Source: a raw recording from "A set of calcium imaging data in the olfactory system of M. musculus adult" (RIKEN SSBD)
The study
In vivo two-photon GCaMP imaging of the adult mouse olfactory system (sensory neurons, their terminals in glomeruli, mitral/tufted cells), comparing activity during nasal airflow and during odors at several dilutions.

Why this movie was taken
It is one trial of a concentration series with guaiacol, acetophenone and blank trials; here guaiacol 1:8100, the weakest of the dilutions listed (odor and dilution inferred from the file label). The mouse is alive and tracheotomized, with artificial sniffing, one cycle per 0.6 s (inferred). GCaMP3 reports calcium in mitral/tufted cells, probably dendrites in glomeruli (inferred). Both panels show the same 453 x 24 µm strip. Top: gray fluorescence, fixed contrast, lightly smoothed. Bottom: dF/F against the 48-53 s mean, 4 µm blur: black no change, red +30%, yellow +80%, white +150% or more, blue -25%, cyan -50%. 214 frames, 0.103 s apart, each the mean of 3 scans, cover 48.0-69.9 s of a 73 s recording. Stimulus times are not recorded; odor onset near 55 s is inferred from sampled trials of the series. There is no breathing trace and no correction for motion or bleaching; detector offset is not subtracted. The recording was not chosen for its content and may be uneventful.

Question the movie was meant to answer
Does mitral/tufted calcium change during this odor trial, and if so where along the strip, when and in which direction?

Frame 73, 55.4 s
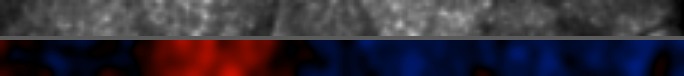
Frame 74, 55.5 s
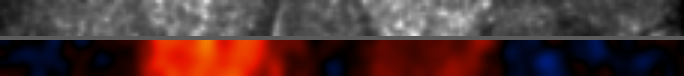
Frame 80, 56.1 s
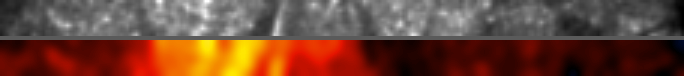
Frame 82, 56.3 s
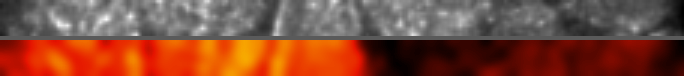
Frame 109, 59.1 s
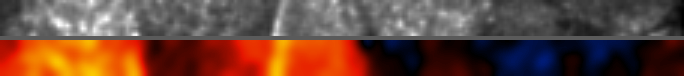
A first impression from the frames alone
The first glomerulus to respond lets go within about 2 s while both flanking glomeruli stay active or strengthen. Seen: the first responder rises at 55.4-55.5 s, peaks near 56.1 s, is low in its core by 57.4-58.0 s and near baseline by 60.4-61.1 s, while both flanking glomeruli remain strongly raised. Its loss is graded: the outer part, next to the third glomerulus, goes first and the strip beside the dim neighbour stays raised. Inference: fading odor alone would not pick out the middle of three active glomeruli. Sensory adaptation in a sensitive receptor population, presynaptic inhibition of its terminals, or suppression recruited by the strengthening third glomerulus could each do it. Early, brief activation at the weakest listed dilution would be an unusual way to code a stimulus, because earliest is not longest.

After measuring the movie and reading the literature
First smell channel to respond quits first
In one mouse smelling weak guaiacol, the glomerulus (smell-relay unit) that responded first faded within about two seconds while two active neighbours lasted about six, probably because its sensitive nose cells adapt or fall silent, an effect already published for another odor.

First, what could not be tested: no sensory-terminal recording, no drug, no repeat at this dilution. The cause is therefore inferred. All counts come from one mouse.

The observation is real. In this guaiacol 1:8100 trial, of three strongly active glomeruli, one rises first by all three onset measures, peaks near 56.2 s, and has lost half its signal by 57.7 s (width 2.16 s). The outer and dim neighbours last 6.5 and 6.4 s. Only the outer one strengthens; the dim one drifts down by about a third. Motion was at most half a pixel, and sustained neighbours exclude whole-field artefacts. Averaging and smoothing cannot create this difference, but make small onset differences unreliable. The graded edge is explained by overlap of two time courses.

A brief early glomerulus beside longer-lasting ones appears in 3 of 3 other odor movies, but the same glomerulus does it in only 1 (guaiacol 1:100, where it decays three times faster and falls below baseline). Being both first and briefest holds in 2 of 4 odor movies, is measure-dependent in acetophenone 1:100, and fails in acetophenone 1:900, where the longest-lasting glomerulus is equal or earlier. The pooled correlation weakens with a raw onset threshold or without one movie. I therefore make no general rule.

A sensitive receptor population that adapts or falls silent remains the best account (about 60%). The dose effect supports it. The sniff-rate ripple disappears from the first responder as it decays (0.111 to 0.028) and returns afterwards, but this is weak evidence: acetophenone removes the ripple from two glomeruli without exciting them (4 of 4 cases), and a transient in the blank keeps its ripple. Those facts leave room for suppression by neighbours (18%) or within the glomerulus (15%). The blank transient, with no neighbour excited, shows that a brief response need not require active flanks, unless a contaminant pulse caused it.

The nearest known paper is PMC11633753: the most sensitive, first-activated glomerulus shifts to rapid adaptation with concentration, with smaller peak and undershoot, and the same is seen in sensory terminals. PMC8059884 reports matching input dynamics; PMC11908152 favours inhibition and PMC8474650 finds stable input, so the literature is not unanimous. What is left is further odor examples and the loss of sniff ripple, with or without excitation, which the unread source paper may describe. The first reader's list contained the likely mechanism; the "unusual code" does not stand. The decisive test is imaging sensory terminals of this glomerulus across dilutions.

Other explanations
1. Suppression recruited by the third glomerulus or other neighbours, about 18%. For: B falls as A grows; acetophenone removes B's and E's ripple without exciting them while other glomeruli are active. Against: E's lone transient in the blank has no excited neighbour, though a contaminant pulse could explain it. The trial-to-trial test the first reader asked for cannot be run: only two guaiacol trials were opened, and A's rise and B's fall overlap in both.

2. Presynaptic or feedforward inhibition within the glomerulus, about 15%. For: gives peak, undershoot and lost ripple. Against: PMC11633753 sees the fall in terminals and argues against circuit inhibition; PMC8059884 finds calcium and glutamate time courses agree. Not tested in this glomerulus.

3. Fading odor pulse, motion, focus, bleaching or other, together about 7%. Against: A lasts until about 62 s; registration in a check. Trial order may matter: if file numbers give order, stronger guaiacol came earlier, so carry-over adaptation is possible and untested.

Separate issue: the graded edge is more likely mixing with the bright process at x about 280 than a spreading release (about 75%).

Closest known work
Nearest: PMC11633753 (opened at selected passages; Sci Adv 2024). Same: mitral/tufted glomerular calcium; the most sensitive, first-activated glomerulus changes from sustained to rapidly adapting with concentration, with smaller peak, below-baseline fall and rebound; also in receptor-neuron terminals; a model attributes it to sodium-channel inactivation under sustained depolarization. Differs: ethyl tiglate, GCaMP6f; no sniff-ripple measurement seen in the passages read; its primary glomerulus lagged others at strong concentrations, whereas B still leads or ties at guaiacol 1:100. Left as new: only guaiacol and acetophenone as examples, and the ripple loss.

PMC8059884 (opened; eNeuro 2021). Same: stronger adaptation in strongly responsive glomeruli, slow recruitment in weak ones; glutamate and calcium time courses correlate (r 0.87-0.90); suppression of calcium goes with suppression of glutamate. Differs: earliest onset not tied to shortest duration in the passages read.

PMC7198493 (opened; Nat Commun 2020). Same: depolarization-induced silencing of receptor neurons, mechanical responses included. Differs: mainly neurons lacking olfactory marker protein.

PMC11908152 (opened; preprint 2025). Same: sensitive glomeruli give smaller output at high concentration; includes acetophenone. Differs: attributes it to inhibition and says it is not rapid adaptation.

PMC8474650 (opened; eNeuro 2021). Output adapts over repeated pulses while input stays stable: contrary to an all-peripheral account.

PMC5684307 (abstract only): primacy code.

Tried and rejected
- Motion, whole-field focus, saturation, repeated frames: rejected.
- Odor offset as cause: rejected, neighbours persist to about 62 s.
- Spreading release at the edge: not supported.
- 'Earliest is briefest' as a general rule: withdrawn. It holds in 2 of 4 odor movies, is tied or measure-dependent in 1 and fails in 1.
- Ripple loss as a marker of overdrive: withdrawn; it occurs without excitation in 4 of 4 cases, and one transient keeps its ripple.
- Earlier onset of B at 1:100 as evidence: withdrawn, depends on the measure.
- Timing of A growth against B decay to settle lateral suppression: inconclusive.
- Ripple phase: not used, noisy once the ripple vanishes.
- 'Unusual way to code a stimulus': not new.

